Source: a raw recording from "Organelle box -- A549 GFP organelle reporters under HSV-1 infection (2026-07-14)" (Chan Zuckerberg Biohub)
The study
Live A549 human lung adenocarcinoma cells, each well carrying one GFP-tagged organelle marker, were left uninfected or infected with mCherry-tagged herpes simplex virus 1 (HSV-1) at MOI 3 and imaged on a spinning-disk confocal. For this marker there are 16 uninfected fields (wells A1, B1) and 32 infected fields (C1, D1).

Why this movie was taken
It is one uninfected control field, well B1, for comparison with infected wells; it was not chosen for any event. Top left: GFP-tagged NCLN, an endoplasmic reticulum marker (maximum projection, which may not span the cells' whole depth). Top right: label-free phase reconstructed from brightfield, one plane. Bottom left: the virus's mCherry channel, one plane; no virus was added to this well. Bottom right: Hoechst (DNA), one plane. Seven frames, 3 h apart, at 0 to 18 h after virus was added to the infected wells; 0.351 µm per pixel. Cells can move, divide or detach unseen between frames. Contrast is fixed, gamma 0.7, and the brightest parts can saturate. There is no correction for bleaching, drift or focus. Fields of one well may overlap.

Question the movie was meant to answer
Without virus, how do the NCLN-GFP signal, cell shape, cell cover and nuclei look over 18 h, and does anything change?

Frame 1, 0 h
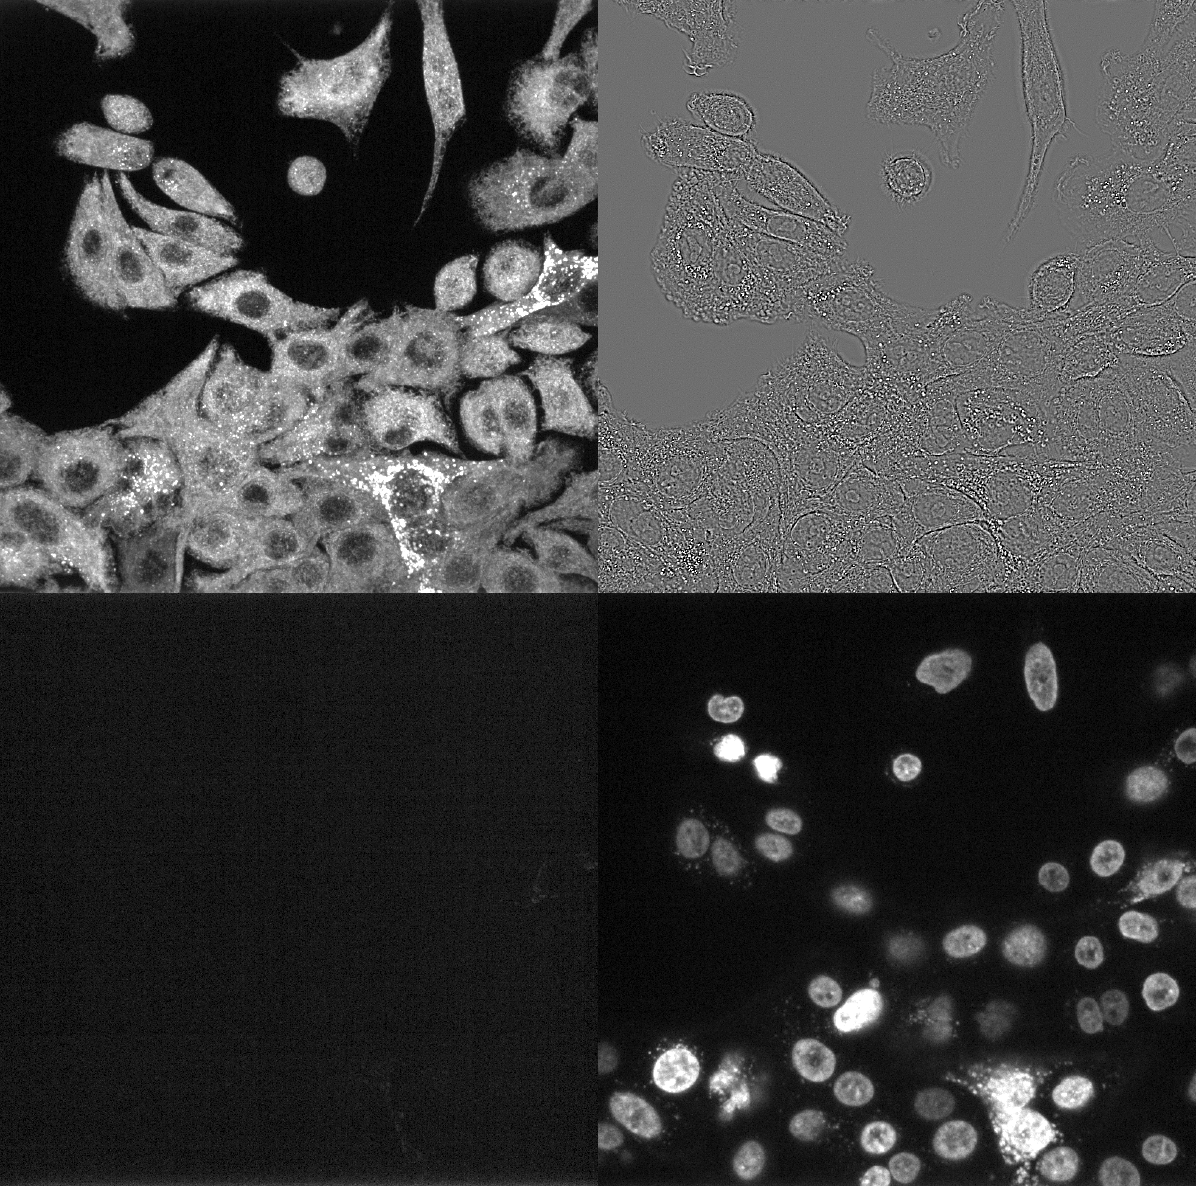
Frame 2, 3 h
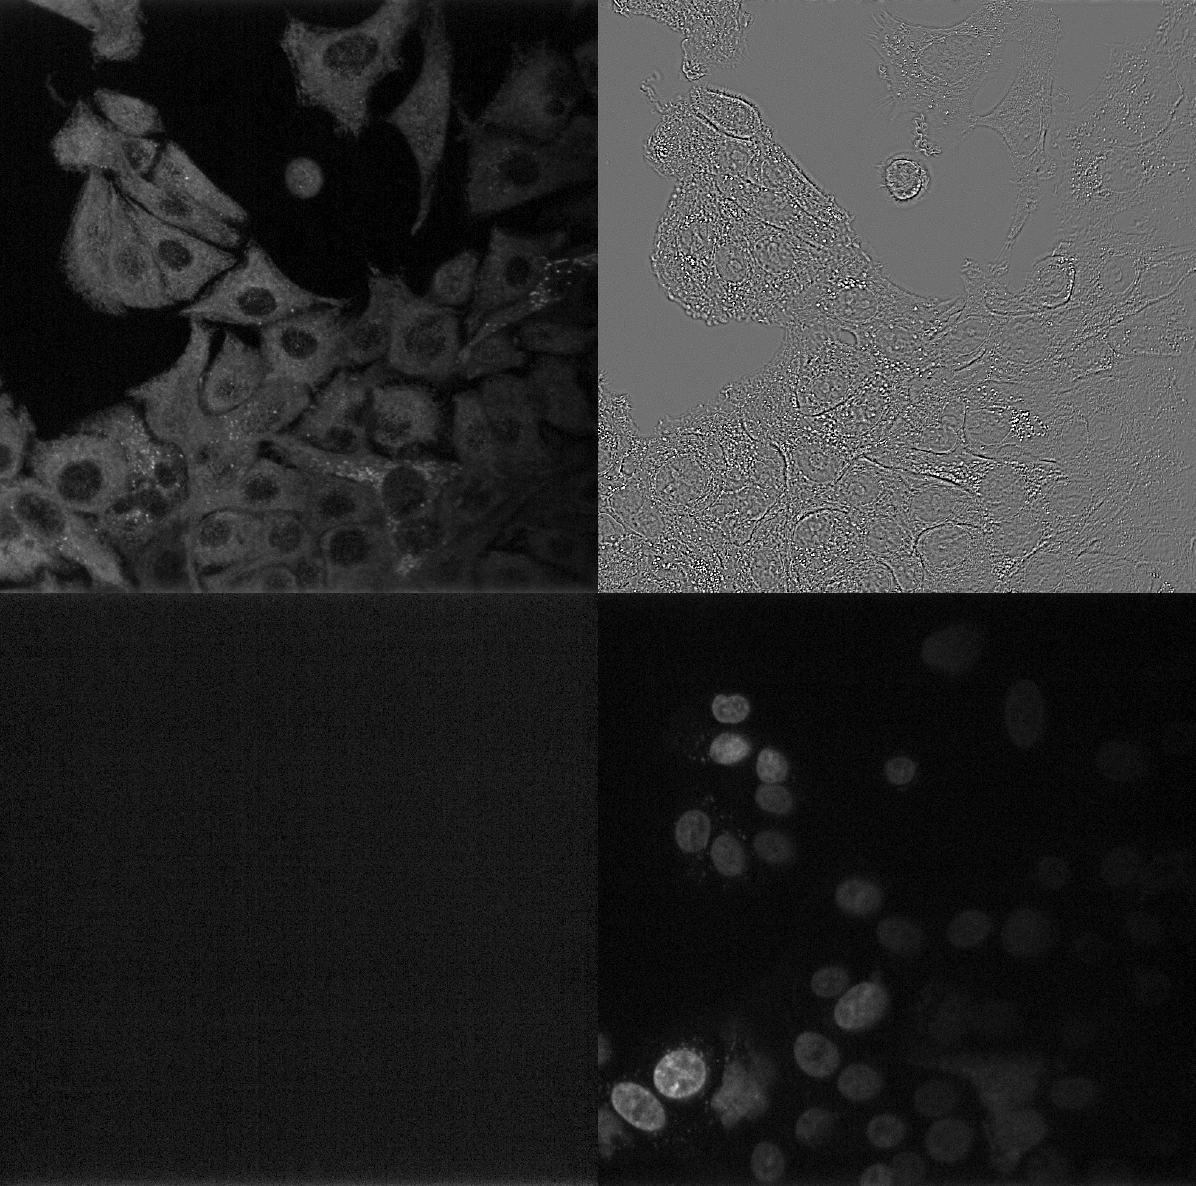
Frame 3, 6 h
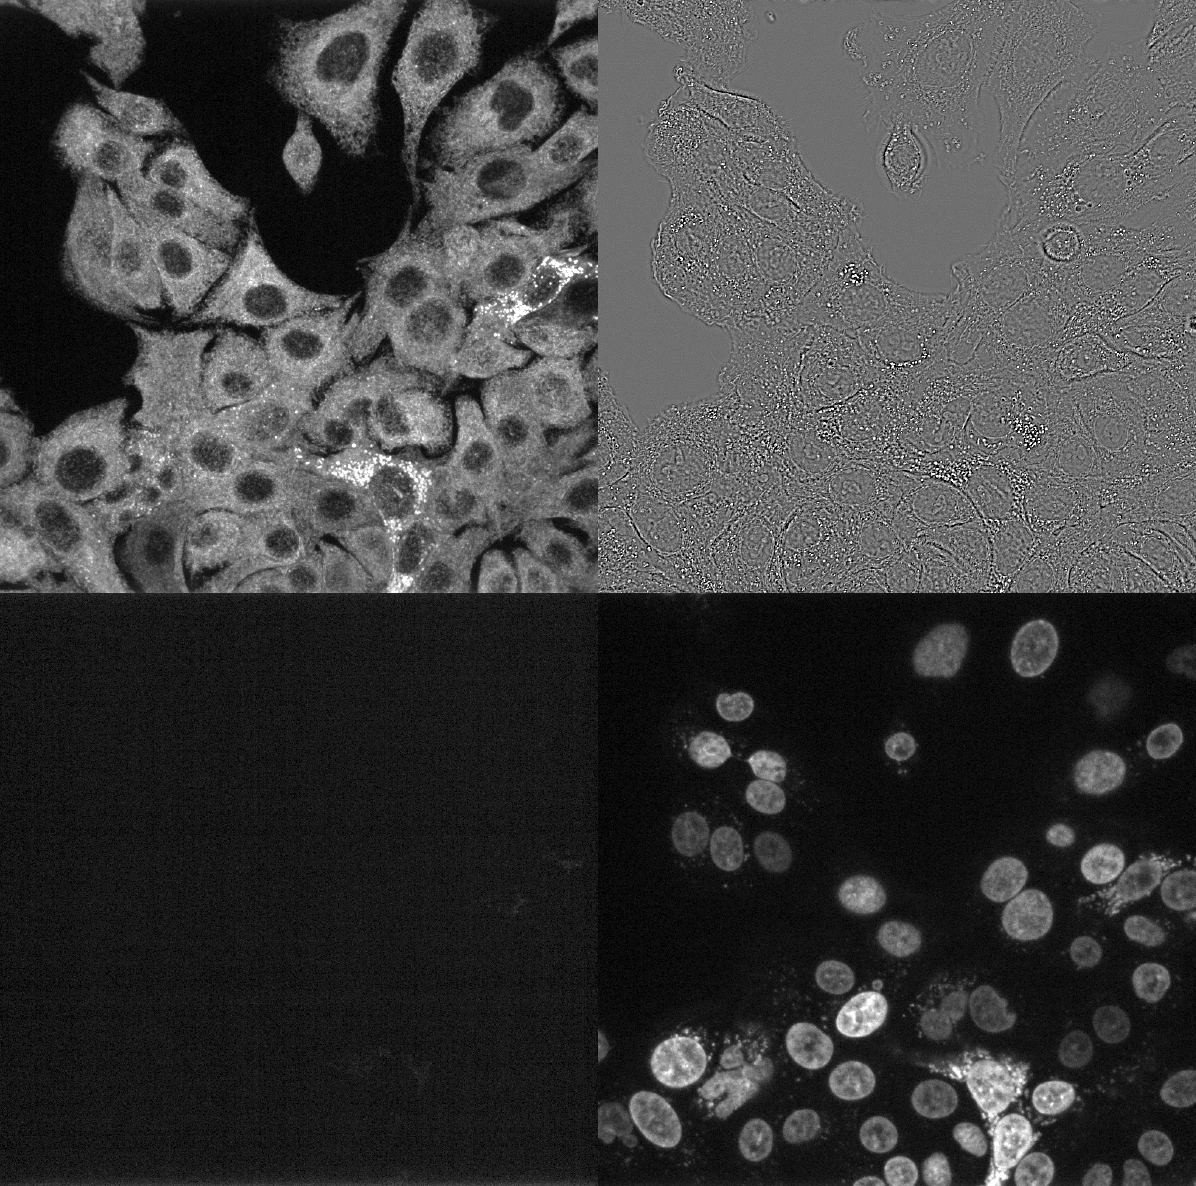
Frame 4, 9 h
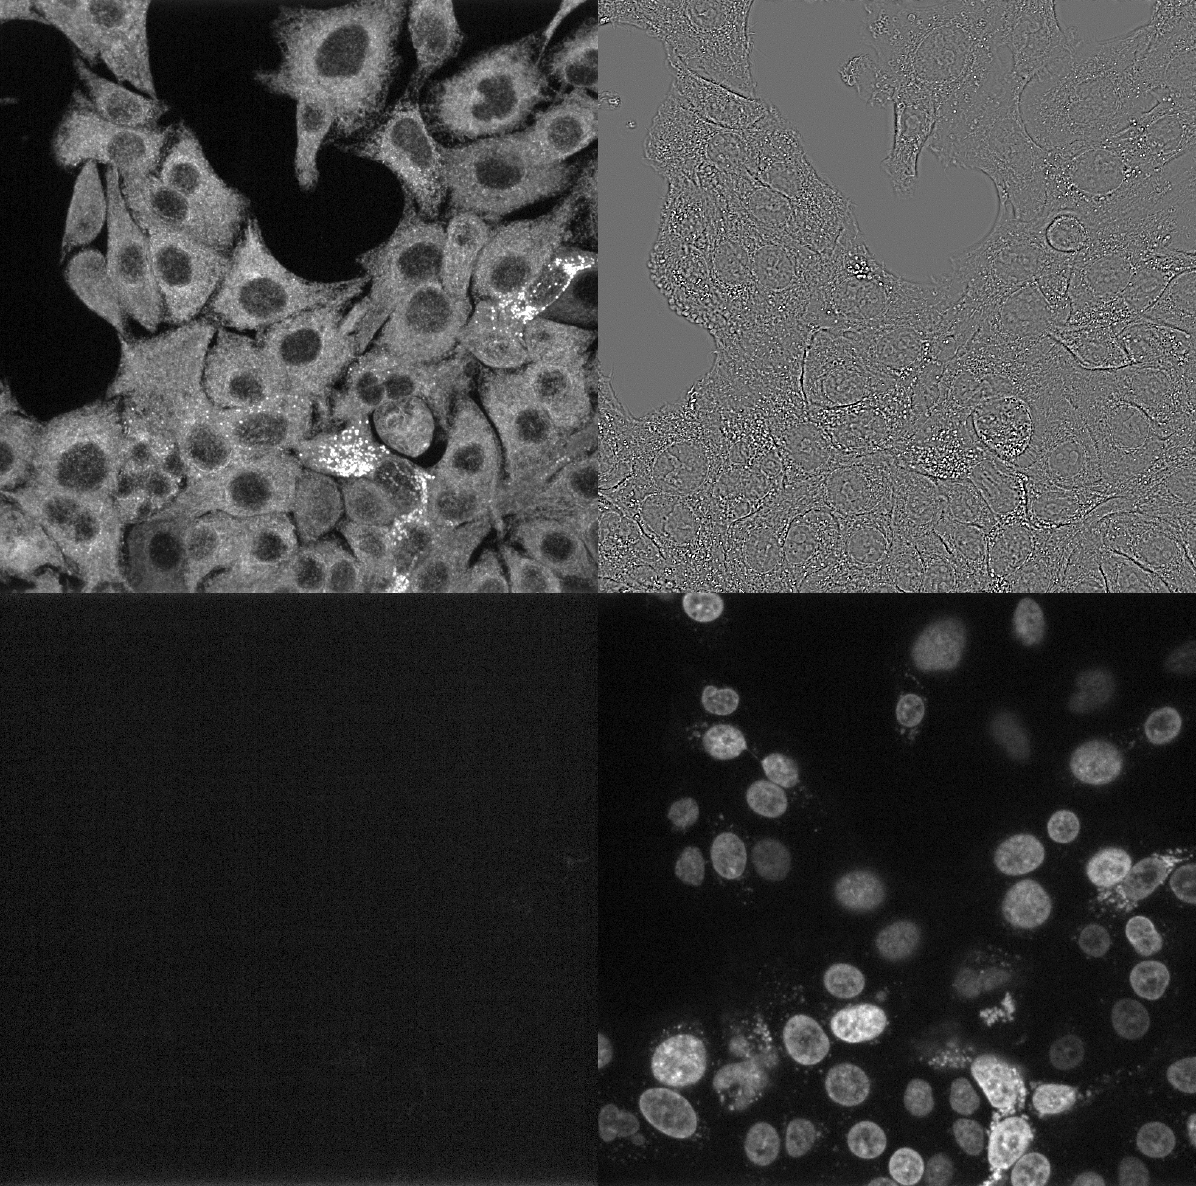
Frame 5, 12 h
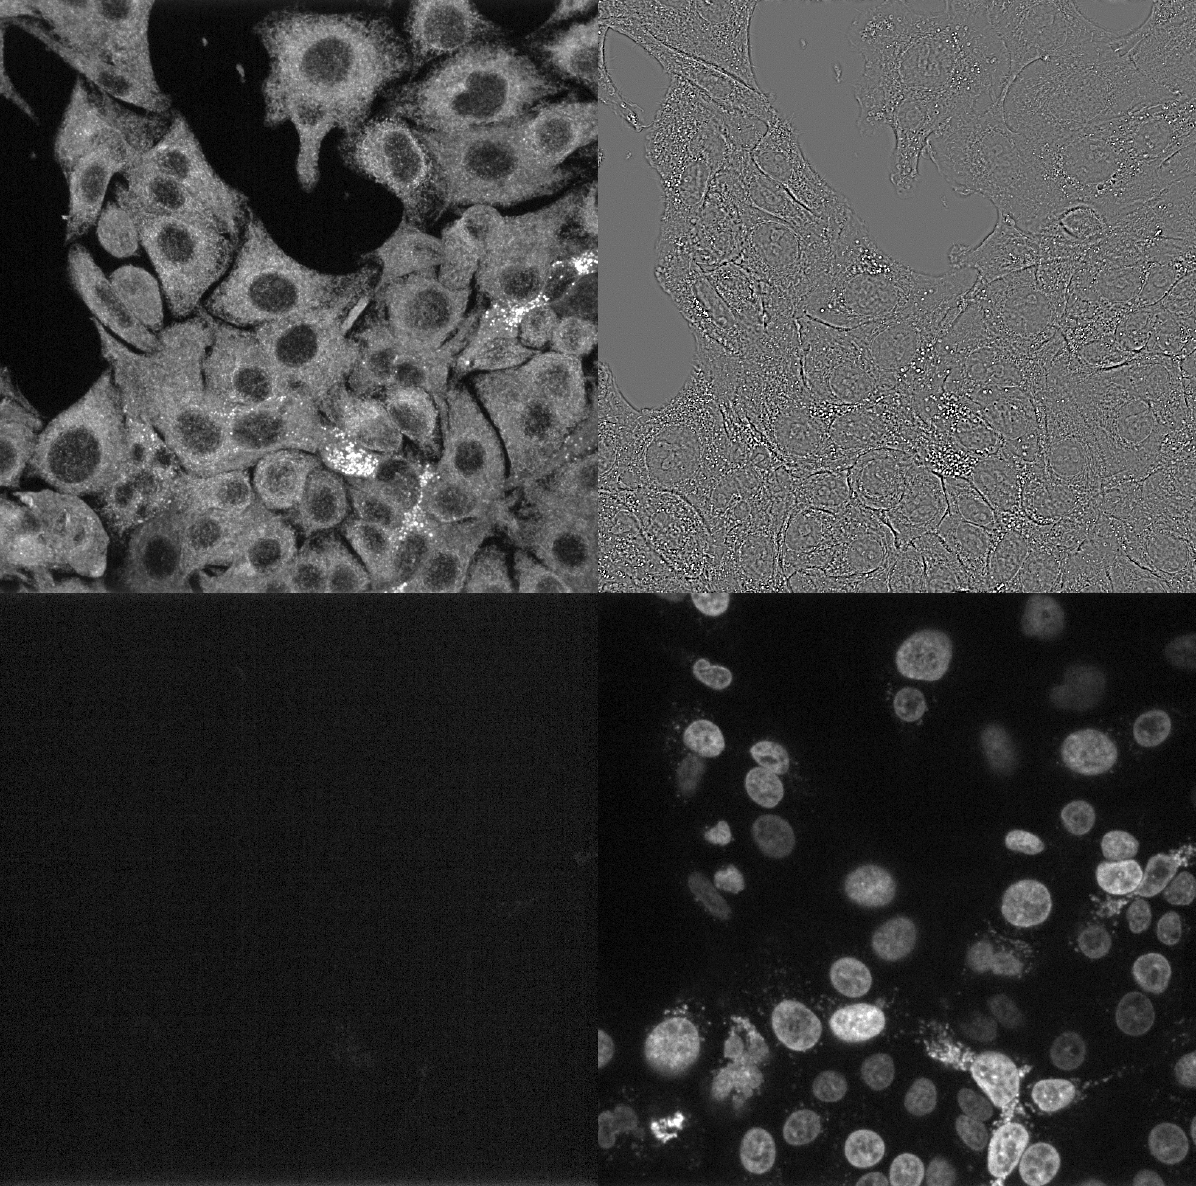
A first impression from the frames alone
Long-lived Hoechst thread joins two tapered nuclei, then disappears. Frames: two compact, bright nuclei at 0 h decondense by 3 h, taper toward each other with a fine Hoechst thread at 6 and 9 h, and look rounder without it at 12 h. Known: chromatin bridges between daughter nuclei can persist in interphase and deform them under tension. Inference: a mis-segregating division before the movie left a bridge that broke or resolved between 9 and 12 h while both cells survived. A single Hoechst plane cannot exclude a thread that moved out of focus.

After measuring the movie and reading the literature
A DNA thread tethers two probable sister nuclei
In an untreated human lung cancer culture, one pair of nuclei that look newly divided is joined by a very thin DNA-stained thread at 9 hours and, less securely, at 6 hours; by 12 hours no thread is visible in the single imaged plane and both cells remain.

A cell that divides with fused, tangled or incompletely copied chromosomes can leave a strand of chromatin between its daughters. The first reader proposed one such strand. Four things cannot be tested here: depth, DNA continuity, the division itself and the moment of loss. There is one Hoechst plane every 3 h. The claim therefore concerns one pair of nuclei in one movie.

At 0 h two small, bright nuclei lie side by side in separate ER-filled bodies at the edge of an island; by 3 h they are larger and textured. This fits sisters just out of mitosis, which is inferred. Part of the 3 h dimming is a frame-wide loss of light.

At 9 h a straight, continuous Hoechst line about 6.5 µm long joins the facing corners; only 5 of 1,500 random segments in the same frame are as strong and unbroken. At 6 h a bent, fainter line joins the same nuclei. It is clear to the eye and scores well when bends are allowed, but a straight-line test does not separate it from background: 149 of 1,500 random segments match. The line crosses a strip of low projected ER signal, so the cell bodies look largely separate.

The corners at its ends are pointed, but such angles are not rare among other nuclei (6-13% of sectors), and the left nucleus does not change its overall elongation. Tension is plausible, not shown.

At 12 h the line is not found. An added in-plane thread of similar strength would be visible, while the gap has grown from 18.6 to 25.1 px. The left corner relaxes; the right nucleus stays elongated against a neighbour, so 'both rounder' is not confirmed. Breakage or resolution is about 60% likely; thinning or loss of focus is the rest.

No clear bridge was recognised in 0 of 5 other movies: three uninfected fields and two infected ones. This negative is weak, since the search ranks puncta and debris above the thread.

The Hoechst panel is not a projection; scaling, gamma and compression could smooth or brighten the thread but not keep it between the same moving nuclei.

The biology is known. Interphase bridges last about 10 h (median) and break under actomyosin force (PMC7347108), persist 3-20 h (PMC10131833) and are associated with distorted nuclei (PMC12528419). The record has no paper. What remains is one uninduced A549 example, useful as a reminder that control nuclei can show division errors. A labelled-histone and BAF z-stack would settle breakage.

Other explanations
1. Thread present at 12 h but too thin or out of plane: about 40% for the disappearance. Injection excludes only an in-plane thread of similar brightness.
2. Cytoplasmic Hoechst puncta aligned by chance: about 8%. Realistic at 6 h alone (10% of random segments match); unlikely at 9 h (0.3%) and for both frames between the same tips.
3. Nuclear-envelope protrusion, or Hoechst in a midbody canal without continuous DNA: about 5%; not separable here.
4. Nuclear shape set by crowding: quite possible for the right nucleus, and tip angles are not rare; this weakens the tension claim but does not explain the line.
5. Processing artefact: under 2%. Hoechst is a single plane, so projection cannot join two depths in it. Size reduction and gamma 0.7 can blur the thread, lift its visibility and hide small gaps, and video compression can smooth it, but none would make a line that follows the same two nuclei through different positions and angles. The ER strip comes from a maximum projection that may not span the cell, so a thin ER link could be missed.
6. Hoechst or light damage as cause: untested; Hoechst can be phototoxic, but the inferred division preceded frame 1.

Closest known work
Nearest: PMC7347108 (opened in passages). Induced chromosome bridges, seen with GFP-BAF, persist into interphase with median lifetime about 10 h from the end of mitosis and break by actomyosin force. Same: hours-long bridge lost in interphase. Differs: hundreds of induced bridges, often over 100 µm; here one uninduced case of about 6 µm, 3 h spacing. Left as new: nothing beyond one more example in A549.
PMC10131833 (opened in passages): says, citing earlier work, that telomere-fusion bridges stay intact 3-20 h. Same duration; differs in induction and ANKLE1 focus.
PMC12528419 (opened in passages): bridged nuclei are oval along the bridge, read as tension. Our pair only weakly resembles this.
PMC8160109 (opened in passages): review of force and TREX1 severing.
PMC10509460 (opened in passages): SiR-Hoechst causes severe anaphase bridges; mentions bridges typical of cancer lines. Different dye.
PMC2851613 (abstract only): HeLa time-lapse, micronuclei and buds from bridges.

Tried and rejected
First straight-ridge search ranked the 6 h thread 98th and 9 h 520th because nuclear masks covered it; it failed its positive control and was not used as a negative. The path search separates 6-9 h from 12 h for this pair but is dominated by puncta and debris. Random-segment test: passes at 9 h, fails at 6 h. Tip-angle test against other nuclei: not exceptional, so tapering is not counted as independent proof. A row of spots in B_1_2 at 3-9 h was rejected as a second bridge because it breaks into puncta. Tapered neighbours in A_1_8 show no thread. Right-nucleus axis ratio (about 2.2) was discarded because a nucleus abuts it. Hoechst totals at 0 h are unusable (saturation). Searches for spontaneous A549 bridges found no specific report.

